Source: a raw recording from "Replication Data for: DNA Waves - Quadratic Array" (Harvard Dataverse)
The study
Cell-free polymer physics, with no cells or enzymes. Solutions of purified, stained DNA are pushed by pressure through a microfluidic channel holding a square array of fixed micropillars (pitch about 18 µm) and filmed. DNA length (1 to about 166 kbp), concentration, buffer and pressure vary between recordings, to see how the solution behaves under different conditions.

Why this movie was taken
It is one condition of a pressure series: 1 kbp DNA, 422 ng/µL, 5x TE with beta-mercaptoethanol (inferred 3%), nominally 1500 mbar. When pressure was switched on or off is unknown. Single widefield fluorescence view, 10x, mid-array (inferred). Grey is DNA-bound dye (YOYO-1 per the paper); brightness roughly follows local DNA amount and illumination. Pillars and walls are dark. There are 225 consecutive raw frames, 21.0 ms apart, exposure 19 ms, from 7.62 to 12.34 s of a 20 s recording. About 1.60 µm/pixel (inferred). Contrast is fixed within the movie, gamma 0.8, and not comparable with other movies. Single molecules are not resolved; fluid can pass several pillars between frames; flow direction is not recorded. Not chosen for its content, so it may be uneventful.

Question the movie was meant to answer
Under this condition, how is DNA fluorescence distributed among the pillars, and does that distribution change over time?

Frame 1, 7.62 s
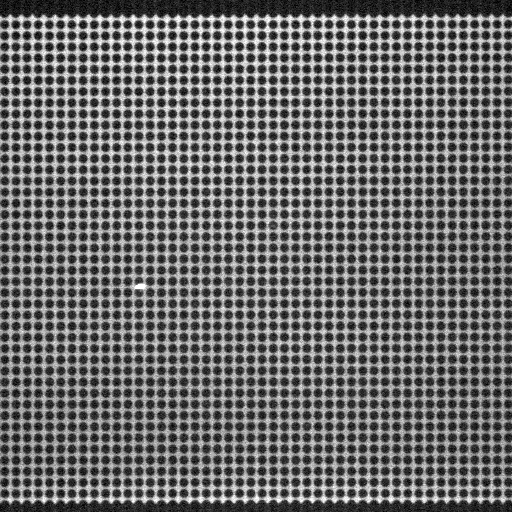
The system is a solution of short double-stranded DNA that pressure should drive through a square lattice of fixed micropillars between two side walls. Each 1 kbp molecule is about 0.34 µm long, only several persistence lengths, so it is a small, fairly stiff coil, tiny beside the gaps. By my estimate, 422 ng/µL is somewhat below the concentration where such coils begin to overlap, so they should entangle little and relax within milliseconds or less. In other work, long DNA in square pillar arrays gathers into device-wide concentration waves at high flow speed, and DNA shorter than the row spacing does not (PMC10893274). This recording tests whether short DNA under high nominal pressure does anything similar.

At present the DNA shows no waves, wakes or one-sided accumulation around pillars, but its lanes are not equally bright. Compared with the same view at 300 mbar, lanes beside the side walls are about 10 to 18% brighter than the typical lane and the dimmest about 7% dimmer, with steps only a few lanes wide. Each stripe keeps its level along the whole view, so uneven illumination cannot explain it. Probably neighbouring lanes hold streams that differ in DNA or dye and were drawn out along the channel by flow. By my estimate, sideways diffusion would soften such narrow steps within about a minute, so that flow is recent or continuing. One intense spot in a lane between pillars is probably a trapped, stained aggregate.

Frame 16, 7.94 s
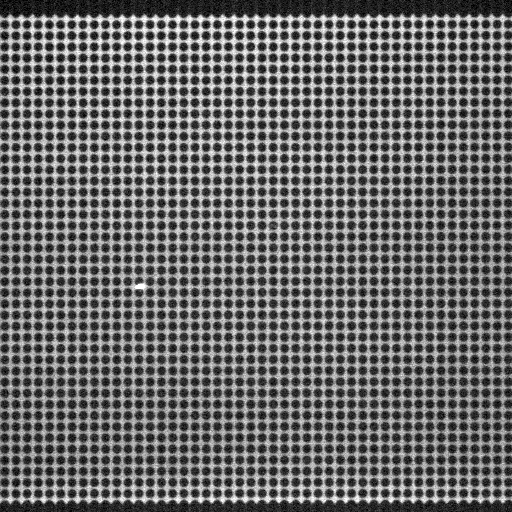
The short DNA keeps its lane-by-lane pattern over this third of a second: the brighter lanes near the side walls and the dimmer ones elsewhere hold their places and run unbroken along the view. No band, wake or front forms or travels across the lanes, and any overall change is at most a few tenths of a percent.

Diffusion alone is unlikely to hide such structure. By my estimate, a 1 kbp molecule diffuses only about 2 µm in this time, so bands spanning several pillars would persist long enough to be seen. The stripes show that the lanes differ, but they lie along the channel and do not travel as waves would. That fits laminar streams passing side by side with little mixing, probably because such short coils relax too fast to store much elastic stress.

The intense spot keeps its place and shape beside its pillar, which supports a stuck or wedged aggregate. Because it is held and trails no visible wake, it does not itself reveal whether the surrounding solution is moving.

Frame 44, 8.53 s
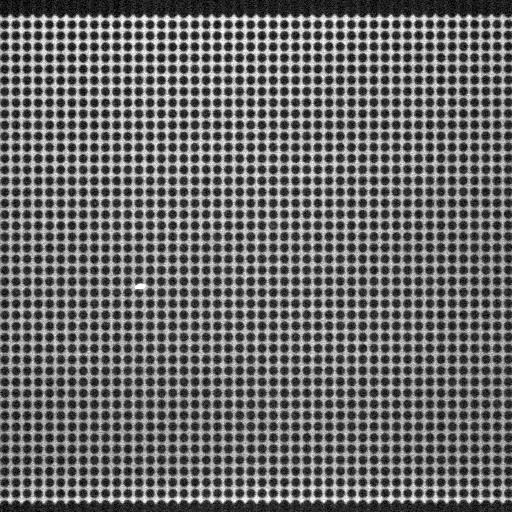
The short DNA keeps the same stripes along the lanes over this further 0.6 s, but its fluorescence has begun to fall. Averaged over the lanes the loss since the start is about 0.4%, just large enough to resolve, and it is nearer 0.7% along one side wall. No travelling band appears, and the aggregate stays fixed beside its pillar with no bright tail or depleted wake.

The absence of travelling bands has now lasted about 0.9 s, so a build-up on that timescale becomes less likely, though slower changes remain possible. A loss this small could come from bleaching of a still solution, a drifting lamp, or incoming solution that carries slightly less stained DNA. If the larger loss by the wall continues, it would favour the last, because lamp drift and bleaching should dim neighbouring lanes nearly alike. If the liquid is flowing, these short coils are probably being carried along with the buffer without being gathered into bands.

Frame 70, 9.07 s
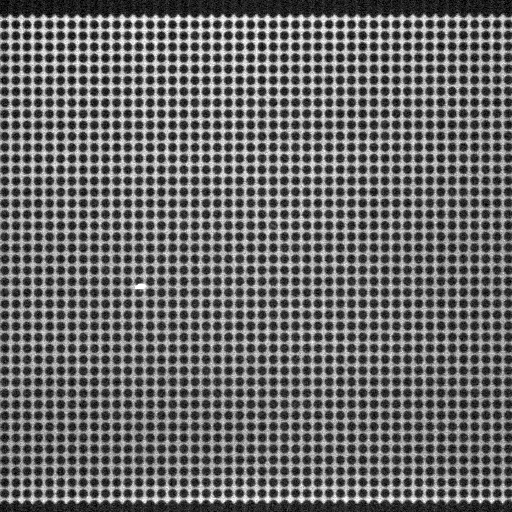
The short DNA is losing fluorescence slowly and unequally from lane to lane. The lanes average about 0.8% below their starting level after 1.45 s, while those along one side wall have lost about 1.7%. The stripes otherwise stay in place, no band or depleted wake travels through the pillars, and the aggregate remains held.

An unequal loss that follows the lanes is hard to get from bleaching or lamp drift. Sideways diffusion out of a bright stream should also brighten its neighbours, yet they dim too. The simplest reading is that solution moves along the lanes and that what arrives from upstream is changing, more so in the stream beside this wall. That is an inference, since no tracer shows the motion. At the pillar scale, these coils probably relax too quickly to build the elastic stress that drives banding in long DNA.

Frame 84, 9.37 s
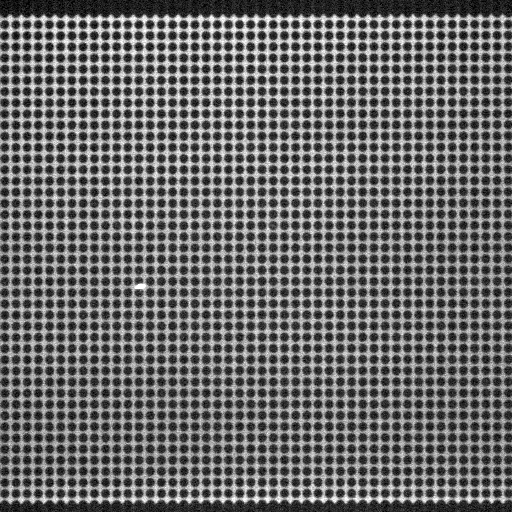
The short DNA shows almost no further change over this 0.3 s: mean lane fluorescence stays about 0.9% below the start, the stronger loss along one side wall holds, and the stripes keep their places. The aggregate stays held beside its pillar without a wake, and no travelling band has formed in about 1.75 s.

One pillar near mid-channel looks less dark than its neighbours throughout the interval. The same site is pale in recordings of this view at lower pressures, so it is a lasting feature of the device, such as a defect or stain, and not the start of a band.

By my estimate, a 1 kbp molecule diffuses only about 5 µm in 1.75 s, still well under one pillar spacing. Diffusion therefore could not have erased a multi-pillar band within this period, so the absence of travelling bands more likely means that none formed.

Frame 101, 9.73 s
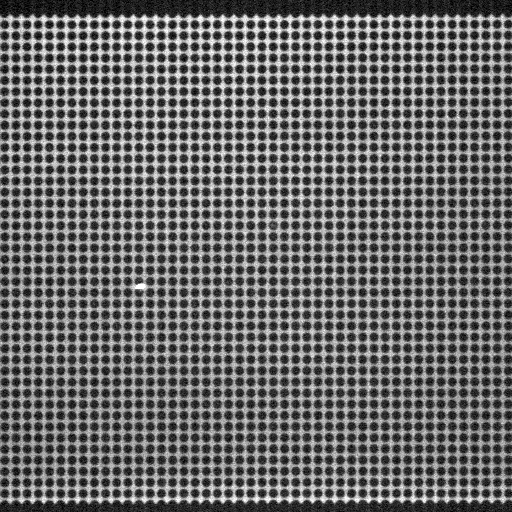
The short DNA keeps its stripes while its fluorescence goes on falling slowly, now about 1.1% below the start on average and about 2.1% along one side wall after 2.1 s. No band or wake travels, and the aggregate stays held beside its pillar. The lanes also fade toward one end of the view, but this fade along the channel matches the lower-pressure recordings closely, so it is illumination. The differences from lane to lane do not match them, so they belong to the solution under this pressure.

My diffusion argument needs a limit: it applies to bands spanning several pillars. By my estimate, molecules can diffuse about 5 µm in 2 s, comparable to the narrow gaps, so in still liquid an older, gap-sized wake could already have faded. The missing fine structure therefore says less than the missing bands. The short coils are probably following the buffer along their lanes without accumulating or depleting around pillars enough to see.

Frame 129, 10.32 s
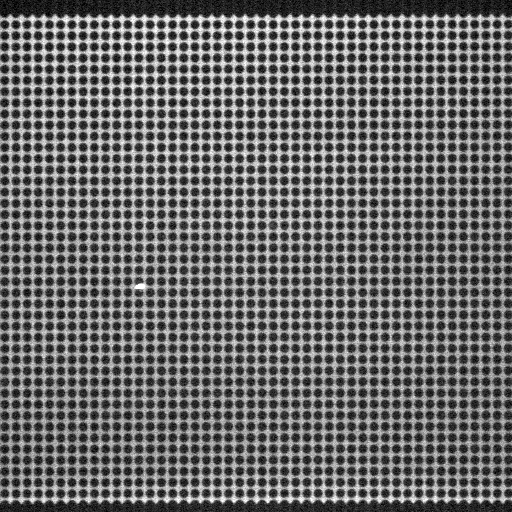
The short DNA again holds its lane pattern as it dims, by about 1.3% on average and 2.8% along one side wall over 2.7 s. The loss within each stripe is closely alike from one end of the view to the other. No band, front or depleted wake travels among the pillars, and the aggregate and the pale pillar near mid-channel stay in place.

If the solution is moving at several pillars per frame, as it can in this device, the roughly 46 pillar spacings along the view would be crossed in about a third of a second. A supply changing over seconds would then alter a whole stripe almost at once, which is what the lanes do. Several fresh volumes would have passed without forming waves, which would fit short coils that recoil too fast to store much elastic stress. A still solution could keep old stripes, but would not readily explain why some fade faster than others.

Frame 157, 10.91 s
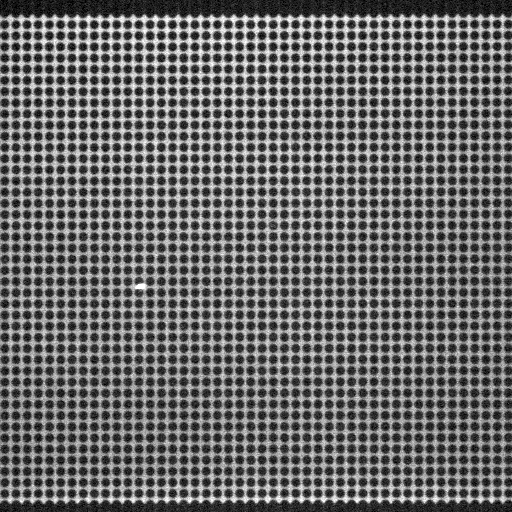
The short DNA continues its slow, lane-dependent dimming, reaching about 1.7% on average and 3.3% along one side wall after 3.3 s, with no band, front or wake travelling through the pillars. The aggregate remains held beside its pillar, and the pale pillar near mid-channel stays at the same lattice site.

A rough estimate shows why flow might not gather these molecules into waves. At about three pillars per frame (assumed, not measured), the solution would move near 2.6 mm/s, shearing at several hundred per second in the roughly 5 µm gaps. A 1 kbp coil probably relaxes in a few tenths of a millisecond, so it would recoil faster than that flow could stretch it. In another pillar design, waves of much longer λ DNA, which relaxes in 1.43 s, needed a Deborah number near 100 or more (PMC10603618); by my estimate these coils would be well below one. Much faster flow would weaken this argument.

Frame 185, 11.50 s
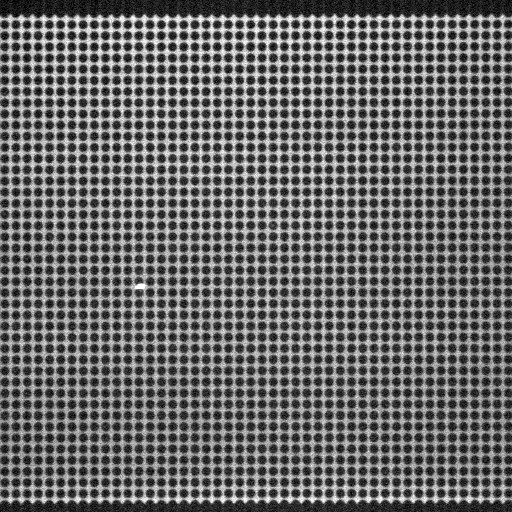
The short DNA still forms no travelling band, front or depleted wake after about 3.9 s. Its lanes keep their stripes but are now about 2.2% dimmer than at the start on average, and about 4% dimmer along one side wall. The aggregate and the pale pillar keep their places.

My relaxation argument has only a modest margin: a severalfold faster flow, possible at this nominal pressure, could deform these coils before they relax. Their size sets a second limit. By my estimate, a 1 kbp molecule already spans roughly 0.17 µm end to end at rest, against a full length of 0.34 µm, so it can stretch only about twofold, whereas much longer DNA can stretch many-fold. Even strongly sheared, these molecules would therefore probably add little elastic stress. That fits the missing waves, while the lane stripes need no elasticity, only streams that already differed upstream.

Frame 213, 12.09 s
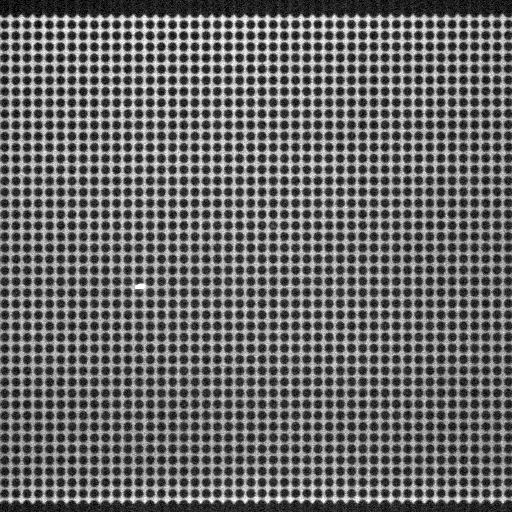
The short DNA reaches 4.5 s, nearly the whole excerpt, with its lane stripes in place and its slow dimming continuing. Fluorescence is down about 2.6% on average and 4.7% along one side wall, so that wall's bright stream is fading relative to the rest. No band, front or depleted wake travels among the pillars, and the pale pillar is unchanged.

The aggregate stays held at its site, lying along the channel axis. Its outline varies slightly between frames, but no more than the camera noise seen at equal brightness elsewhere, so it gives no sign of liquid tugging at it. The recordings of this view at 50 to 300 mbar lack it, so it is not a fixed feature of the device.

For the question asked, this condition shows stripes of unequal brightness that run along the channel and dim unequally over seconds. They are best explained by solution flowing along the lanes, carrying small differences from upstream.

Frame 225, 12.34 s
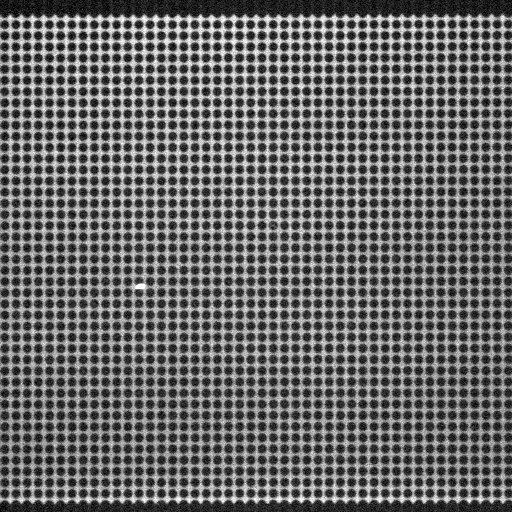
The short DNA ends the excerpt with the stripes it began with, and no band, front or depleted wake has travelled across it in about 4.7 s. The last quarter second adds no clear change on average: the lanes stand about 2.6% below their starting level, and about 5% below it along one side wall. The aggregate and the pale pillar hold their places.

These readings have limits. If the solution moves several pillars per exposure, pillar-sized variations along the flow would be blurred away, although lane-to-lane differences and wider bands survive. Widefield imaging also sums over depth, so layering from floor to ceiling could be hidden.

Within those limits, the DNA shows no wave-like sorting. The short, fast-relaxing coils probably store too little elastic stress for that, and instead keep whatever lane-to-lane differences the incoming solution brings. A tracer or a recorded pressure step would be needed to measure the flow.

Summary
The system is a solution of purified 1 kbp DNA filling a square lattice of fixed pillars, through which pressure should push it. These molecules are short, fairly stiff coils, somewhat below overlap at this concentration by my estimate, and probably relax in under a millisecond. In other work, concentrated long DNA forms device-wide waves in square arrays, and DNA shorter than the row spacing does not (PMC10893274).

From 7.62 to 12.34 s the DNA formed no travelling band, front or wake. It was not even from lane to lane, however. Relative to the same view at 300 mbar, lanes beside the side walls were about 10 to 18% brighter than the typical lane and the dimmest about 7% dimmer, in stripes running unbroken along the channel. Fluorescence also fell slowly, by about 2.6% on average and 5% along one side wall. One intense spot, probably a stained aggregate, stayed in its lane.

The stripes are probably laminar streams that differed in DNA or dye upstream, and the unequal dimming suggests a changing supply. This favours flow along the lanes, though no tracer shows it directly. The coils probably recoil too fast, and can stretch too little (about twofold by my estimate), to organise into waves.

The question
Under this condition, DNA fluorescence is even along each lane but unequal between lanes, being highest beside the side walls. The pattern keeps its place over 4.7 s while slowly dimming, most along one wall. Recordings of the same view at 50 to 300 mbar share the fade along the channel, which is therefore illumination, but they lack these sharp stripes and hold their brightness to about 0.1% per second, against about 0.6% here.

The movie answers the question clearly for whole lanes and for bands spanning several pillars; even a faint regular travelling band would have been detected. It answers only partly at finer scales, because fast flow would blur pillar-sized variation and widefield imaging sums over depth. It does not give flow speed or direction, nor show whether a lane is brighter because of more DNA, more dye or a deeper channel. A roof bulging under pressure should brighten mid-channel, the opposite of what is seen, so it is an unlikely main cause.

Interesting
1. The stripes and their unequal fading are the main event. Uneven loading, or lanes partly clogged upstream, could feed neighbouring lanes with different solution. I am confident that the stripes are real and not illumination, and moderately confident that flow carries them. Filming the inlet and the array together through a pressure step, with a second inert dye, would separate these causes.

2. The bright aggregate stays at one site, with no visible wake, and is absent from the recordings at 50 to 300 mbar. It could be DNA clumped by dye or impurities and wedged between pillars. Its slight flicker is no larger than camera noise. I am confident that it is held, but unsure what it is. DNase treatment or filtering the sample would help.

3. One mid-channel pillar is paler at the same site throughout, and in all four lower-pressure recordings. I am confident that it is a fixed feature of the device, and unsure whether it is a fabrication defect or adsorbed DNA. Imaging the array before loading and after a buffer rinse would tell.

4. The slow dimming could partly be bleaching or lamp drift. Neither readily explains why lanes along one wall fade about twice as fast as the average. Bleaching a small patch and watching whether it is swept away would reveal flow directly.

